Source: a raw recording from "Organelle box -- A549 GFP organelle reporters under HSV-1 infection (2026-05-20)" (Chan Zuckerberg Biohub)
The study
Live human lung adenocarcinoma A549 cells, each well carrying one GFP-tagged organelle marker, were left uninfected or given mCherry-tagged herpes simplex virus 1 at MOI 3 and imaged on a spinning-disk confocal every 3 h. With this marker there are 9 uninfected fields (well D4) and 14 infected fields (well C4). Fields of one well may overlap and are not independent replicates.

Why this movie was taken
It is an uninfected control field from well D4, for comparison with infected fields. Top left: GFP-EEA1, marking early endosomes (maximum projection, which may not span the whole cell depth). Top right: label-free phase reconstructed from brightfield, one plane. Bottom left: the viral mCherry channel, one plane; no virus was added here. Bottom right: Hoechst (DNA), one plane. Eight frames, at 0 to 21 h after virus was added to the infected wells; 0.349 µm per pixel. Contrast is fixed, gamma 0.7, and the brightest parts can saturate. Bleaching, drift and focus are uncorrected, and cells can move, divide or detach unseen between frames. It was not chosen for what it shows and may be uneventful.

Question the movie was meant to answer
Without virus, how do the EEA1 signal, the cells and their nuclei look over 21 h, and do they change?

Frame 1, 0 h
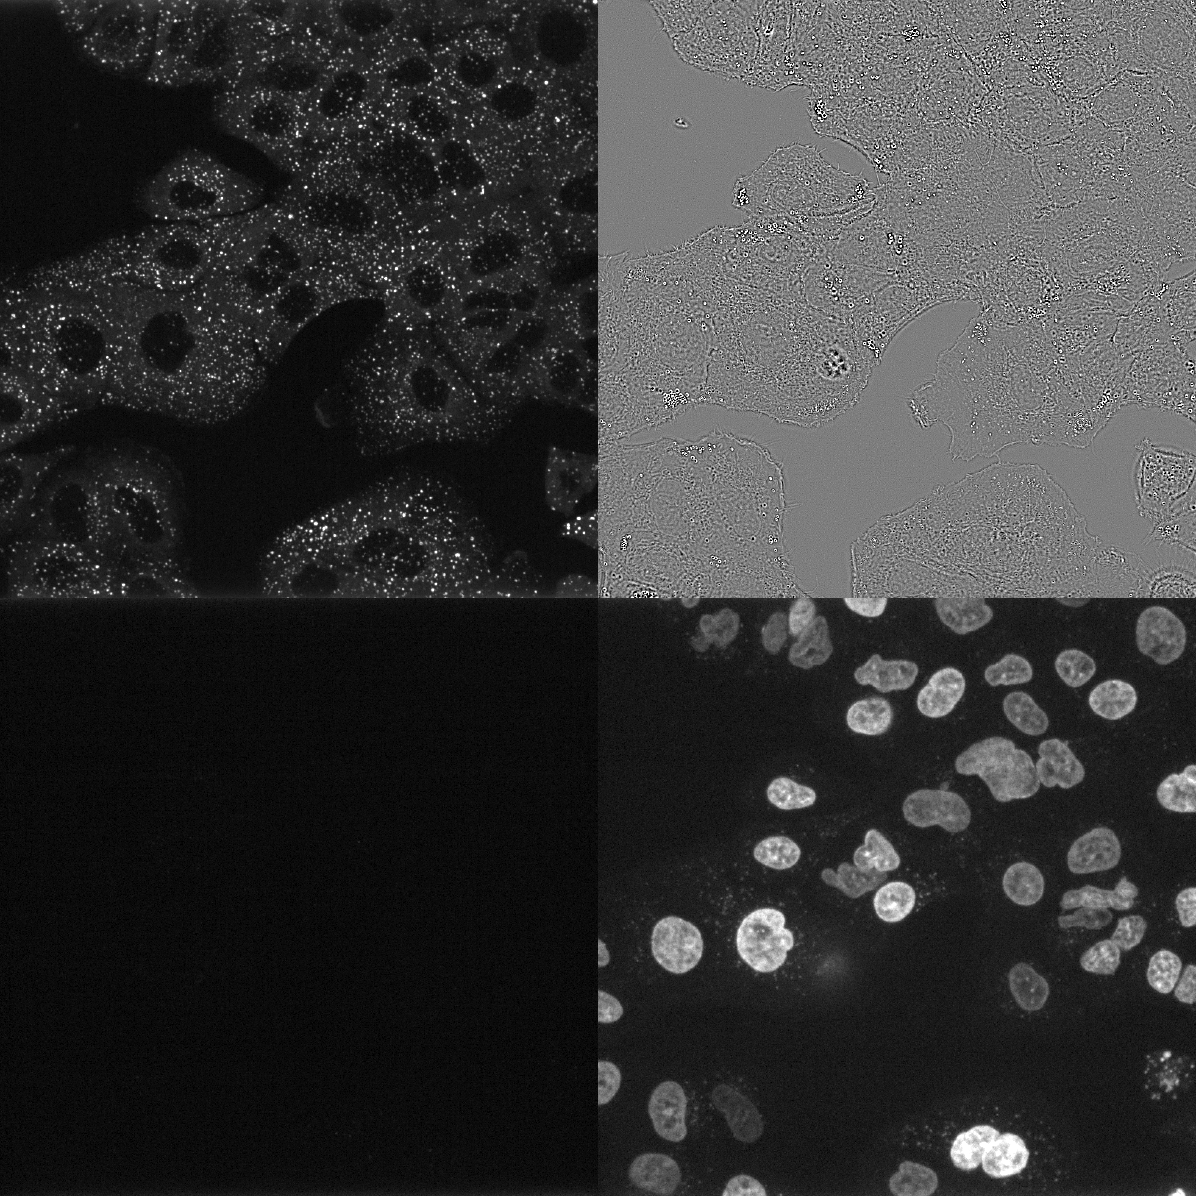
These A549 cells, an epithelial line from a lung adenocarcinoma, are sorting what they take up from their surface through early endosomes. From other work, EEA1 binds Rab5 and the lipid PI3P on these vesicles and tethers them so that they can fuse [PMC12162657]; cargo then recycles to the surface or goes on to lysosomes. The experiment asks whether HSV-1 alters this compartment, and this uninfected field shows what time and culture alone do.

The cells are spread and attached, forming cohesive islands with free edges facing bare substrate. GFP-EEA1 marks separate puncta dispersed through each cytoplasm, about 60 detectable per cell on average and more in the largest, over a dim haze that is probably the unbound cytosolic pool. The nuclei exclude it, and the few puncta over them probably lie above or below in the projection. Endosome size and brightness vary between cells, with especially bright puncta in the large cell at the lower edge.

Most nuclei are intact and in interphase, though some are lobed, large or closely paired, as expected of an aneuploid cancer line. One small cell near the right edge has only scattered Hoechst specks instead of a nucleus, so it is probably dying or dead. A granular round body with blurred Hoechst sits on the left island near its free edge, beside the largest nucleus; it is probably a dead cell resting above the plane. Faint cytoplasmic Hoechst dots elsewhere may be dye held in acidic vesicles or mitochondrial DNA. The viral mCherry channel is dark, as expected.

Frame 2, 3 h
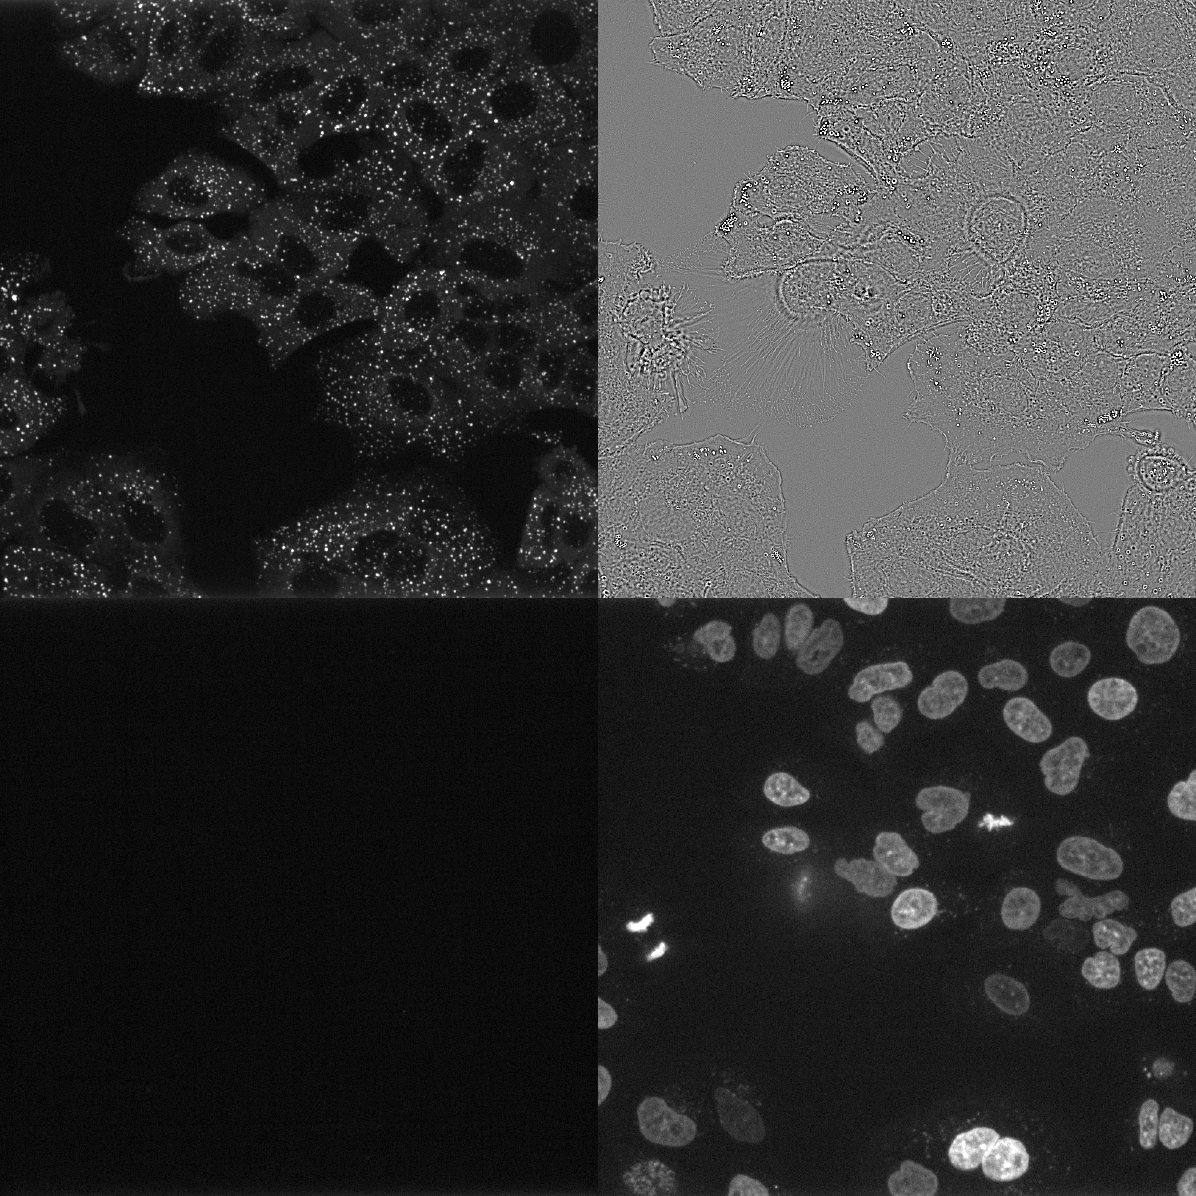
Several cells entered or completed division over these 3 h, as expected of a proliferating line. In the left island the two large cells' interphase nuclei are gone. One, probably the left cell, now has two parallel condensed chromatin bars, so its sister chromatids have separated (anaphase or telophase). The other has probably rounded up, with a faint plate-like Hoechst signal, perhaps dim because the taller cell lifts its DNA out of the plane. Long retraction fibres radiate from it across newly bared substrate, marking where it was spread.

Within the sheet another round cell holds a metaphase-like plate where a large lobed nucleus lay nearby. A clumped nucleus at the lower left suggests prophase, and two small adjacent nuclei at the upper left are probably new daughters.

EEA1 endosomes remain punctate in interphase and rounded cells, so division rearranges them without obvious loss. The speckled cell near the right edge now has a small, compact Hoechst remnant, supporting death. The viral channel stays dark.

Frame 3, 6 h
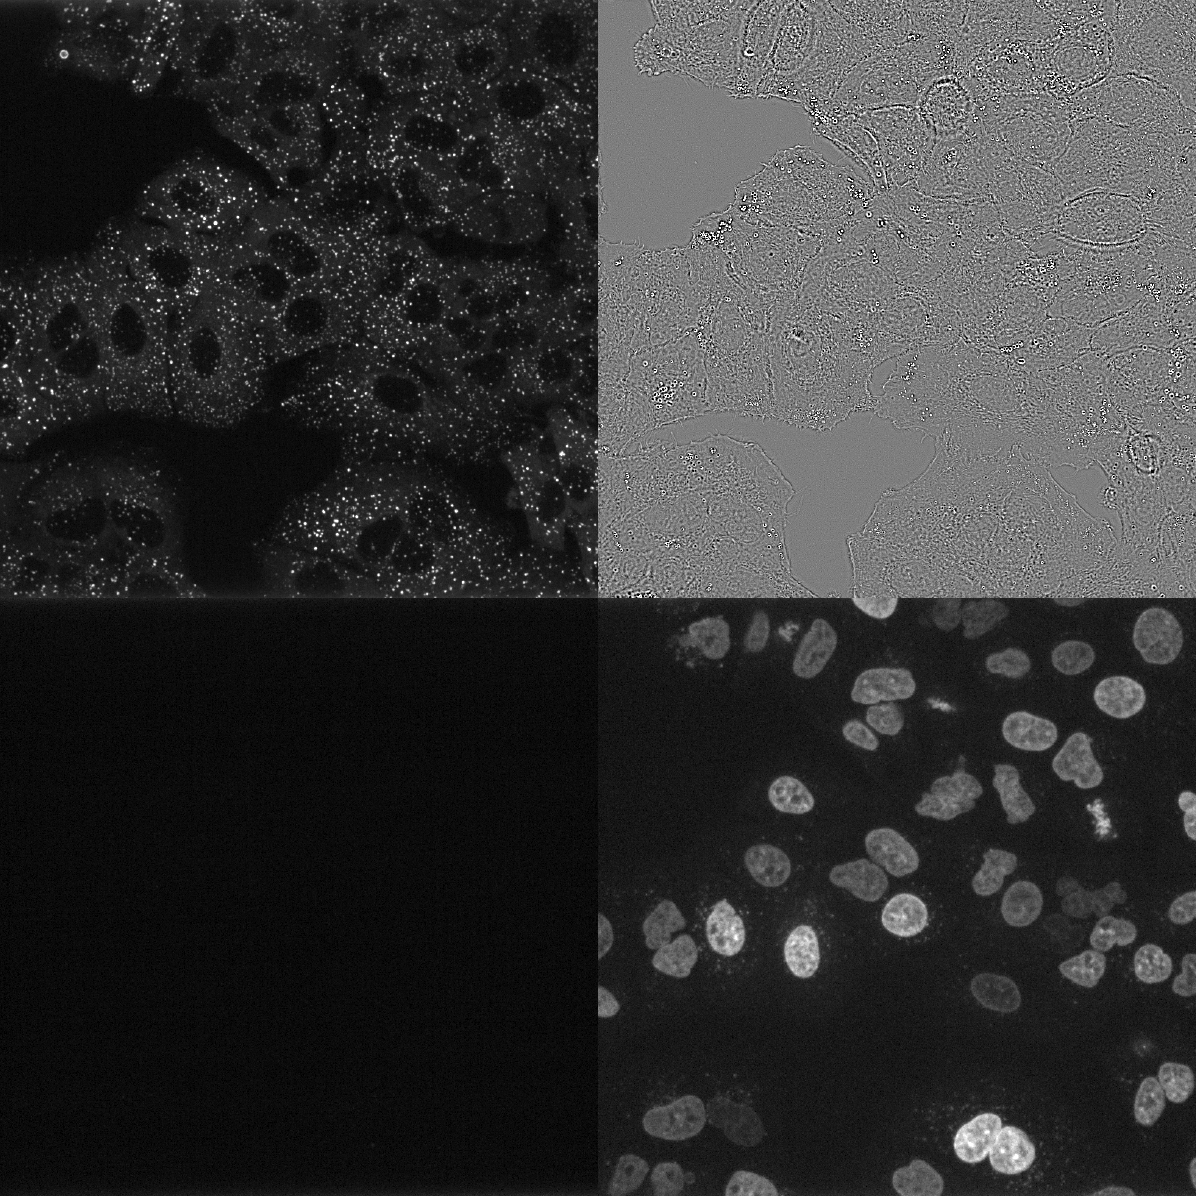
The cells divided at 3 h have finished and re-spread, closing the gap between the left island and the main sheet. The rounded cell with retraction fibres has probably produced the two bright, compact nuclei now flanking a fresh cell border. These daughters cover much of the substrate its fibres marked. In other adherent cells, such fibres keep integrin attachments that guide daughters back into the mother's footprint [PMC7614879], which may have helped here. The anaphase cell has probably left the paired nuclei to their left. The former metaphase plate has probably given two irregular nuclei of nearly equal size (about 170 and 160 µm²), one on each side of it along the expected spindle axis. The larger irregular nucleus beside them is probably the interphase neighbour seen at 3 h, unchanged in area. Two smaller nuclei replace the clumped lower-left nucleus, supporting prophase.

Three more cells have condensed their chromosomes: two in the sheet show plate-like chromatin inside rounded outlines, and one near the upper left has a less ordered clump. Division is therefore continuing, unsynchronised.

The likely daughters at left contain many EEA1 puncta, consistent with endosomes being shared at division. At the upper-left free edge, one bright EEA1 ring about 3 µm across is probably a macropinosome, a large fluid-filled vesicle that can recruit EEA1 through PI3P [PMC4179697]. The speckled dying cell's Hoechst remnant is fainter, though a focus shift could contribute. The viral channel remains dark.

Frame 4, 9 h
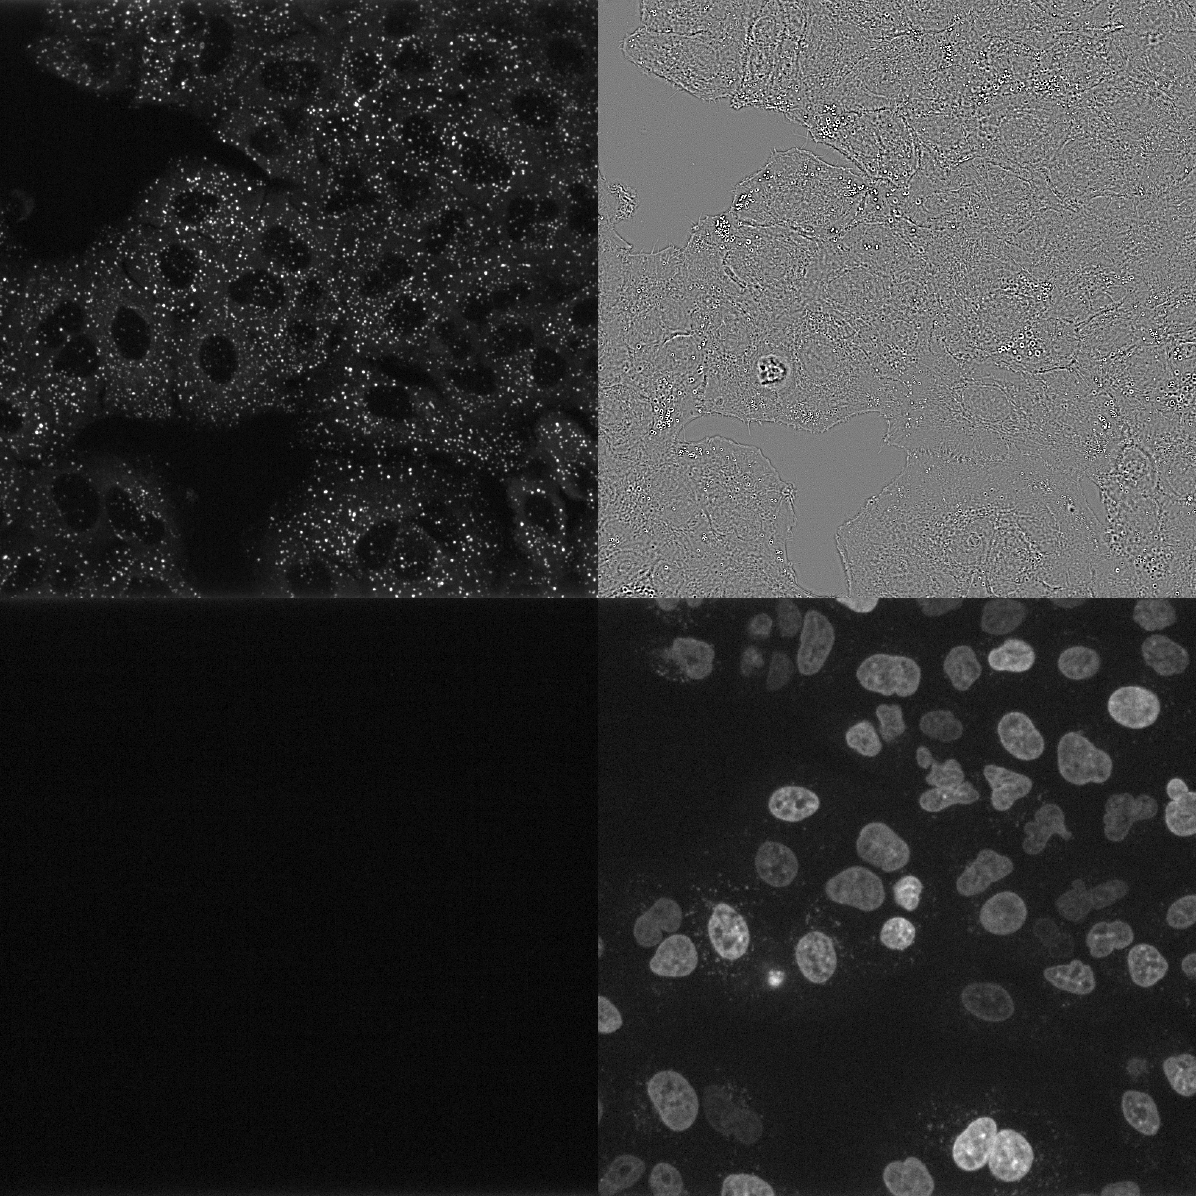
The mitoses caught at 6 h have ended, and no clear metaphase plate is visible now, so this is a lull between unsynchronised divisions. Two strongly lobed nuclei flank the site of the plate nearer the right edge, and two smooth ones probably descend from the other. The upper-left clump has given way to several small, dim nuclei or fragments, so its outcome is uncertain. A bright round interphase nucleus mid-sheet is now two small compact ones, probably daughters of a division wholly between frames.

The large irregular nucleus mid-sheet, which was in interphase at 3 and 6 h, now looks like two overlapping lobed masses with a small separate DNA body beside them. Its cell may have divided unseen between frames, or one multilobed nucleus may be pulling apart. The small body could be a micronucleus from chromosome mis-segregation, common in aneuploid lines, or a lobe joined outside the plane. The likely sisters from the 3 h metaphase remain single, irregular nuclei.

The granular round body, probably a dead cell and present on the left island since 0 h, now lies farther left with a compact Hoechst spot. Neighbouring nuclei persist, so it is probably a loose passenger rather than one of them dying. EEA1 endosomes remain dispersed puncta, and the viral channel stays dark.

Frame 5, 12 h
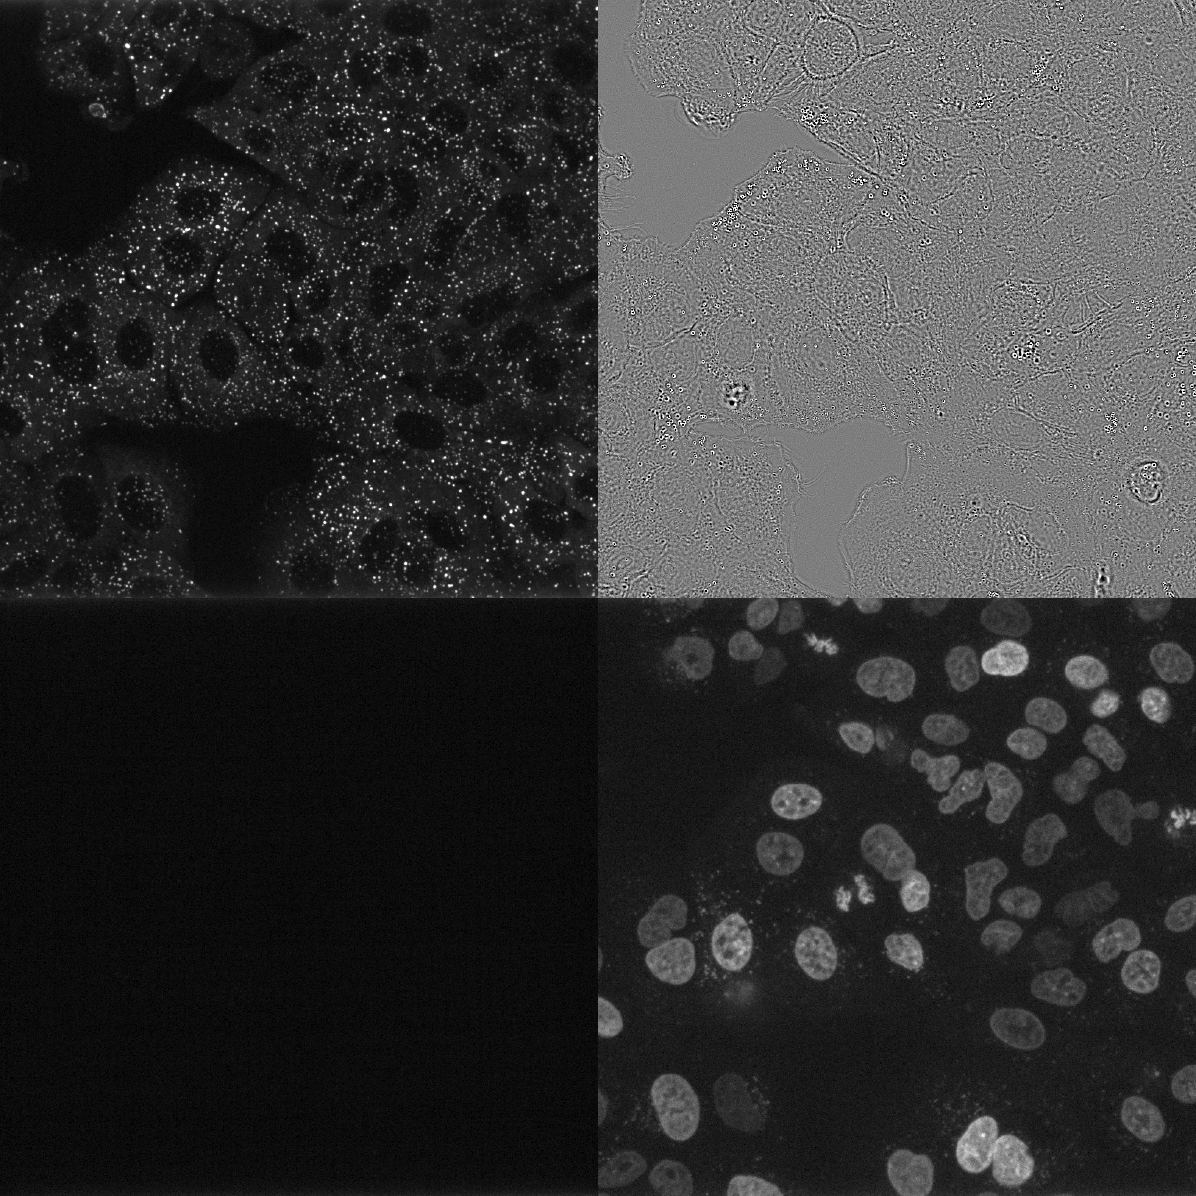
The lull has ended, and a new, unsynchronised set of cells is dividing. Near the upper left, a previously elongated nucleus has become a metaphase-like plate inside a rounded cell with retraction fibres. Mid-sheet, a large interphase nucleus has been replaced by two separated chromatin masses, indicating anaphase. At the right edge, a lobed nucleus has condensed into an unordered clump, probably prometaphase. Several single nuclei have given way to close pairs, including the bright round one at upper right, now two compact nuclei that are probably daughters.

The upper-left nuclei are now smooth, making a completed division more likely than fragmentation. The two overlapping lobed masses mid-sheet have separated into distinct nuclei, and the possible micronucleus now appears continuous with one of them, favouring a nuclear bleb.

The dead body has shifted and its Hoechst blurred, consistent with loose attachment above the plane. EEA1 stays punctate in most cells; the metaphase cell shows few puncta, though the projection may miss its height. A bright EEA1 ring about 5 µm across lies in a ruffled protrusion at an upper-left free edge. This is probably a macropinosome, since these form from ruffles and can recruit EEA1 [PMC4179697], though a bleb is possible. A smaller ring appeared at the same margin at 6 h. The viral channel stays dark.

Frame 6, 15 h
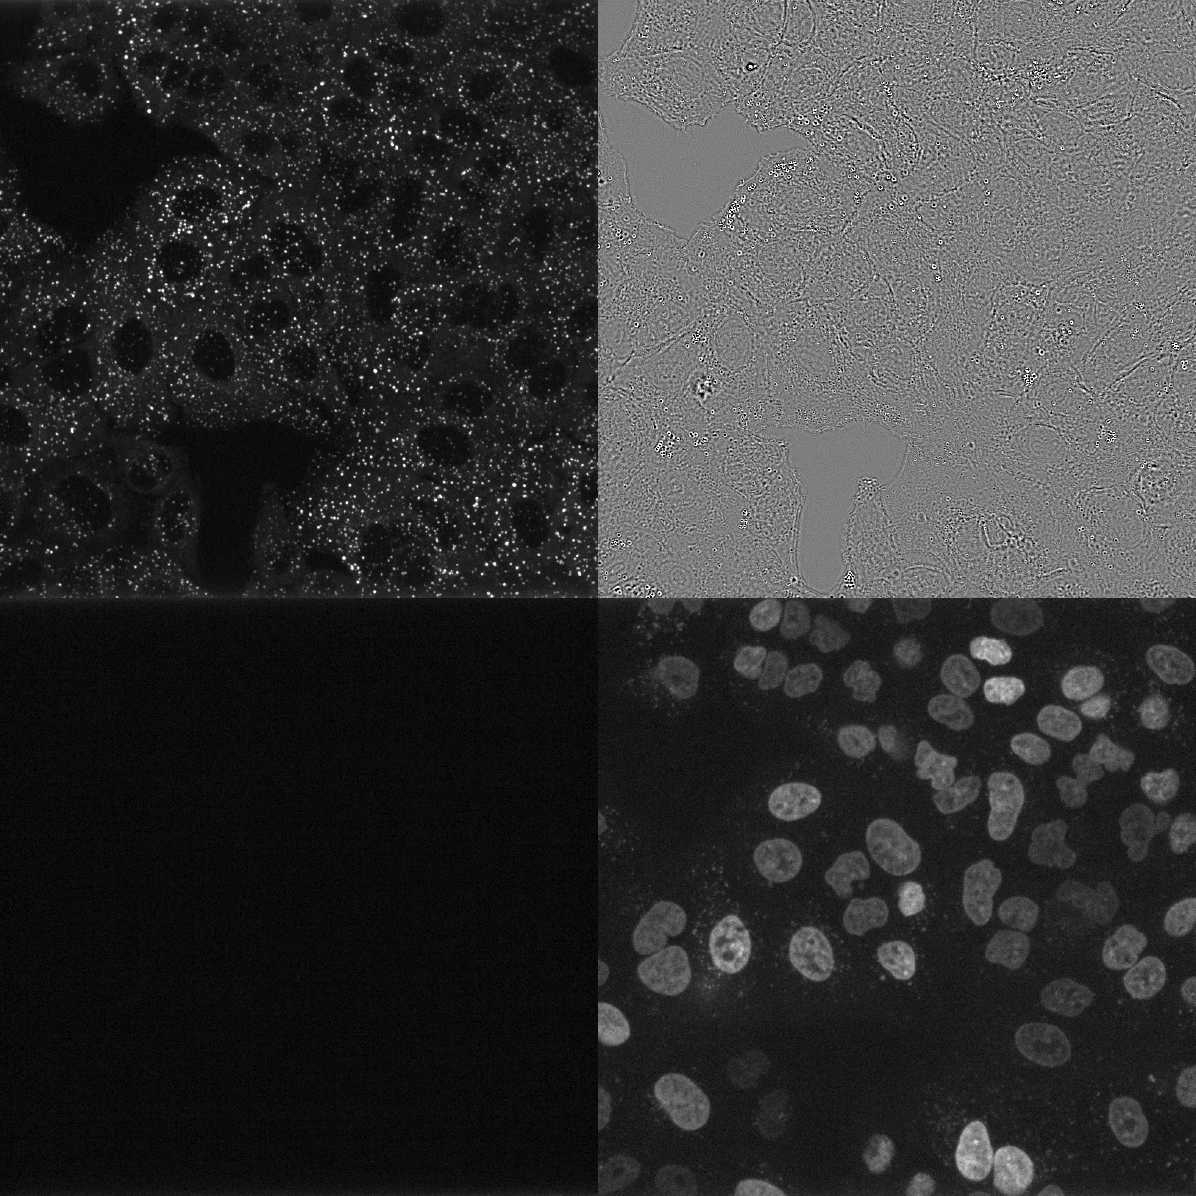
The three mitoses seen at 12 h have ended, and several other cells have probably divided entirely between frames, so this uninfected sheet is still proliferating. Two interphase nuclei flank the former upper-left plate, a curved and an irregular nucleus replace the mid-sheet anaphase masses, and two compact nuclei replace the right-edge clump. The brightest upper nucleus, the large one to its left, the dim lower-left nucleus and one at the lower edge have each given way to smaller pairs, probably daughters. No clear mitotic figure remains. With 3 h sampling, such lulls do not imply arrest.

The lower-left daughters probably occupy two small cells with few EEA1 puncta, whether from sharing at division or from cell height. Elsewhere the endosomes remain punctate and dispersed. The upper-left EEA1 ring has gone, so it was transient.

Spreading cells have closed the cleft beside the upper-left island and advanced into the larger gap. Some nuclei remain strongly lobed, including one near the right edge. The dead body has drifted farther left, and the viral channel stays dark.

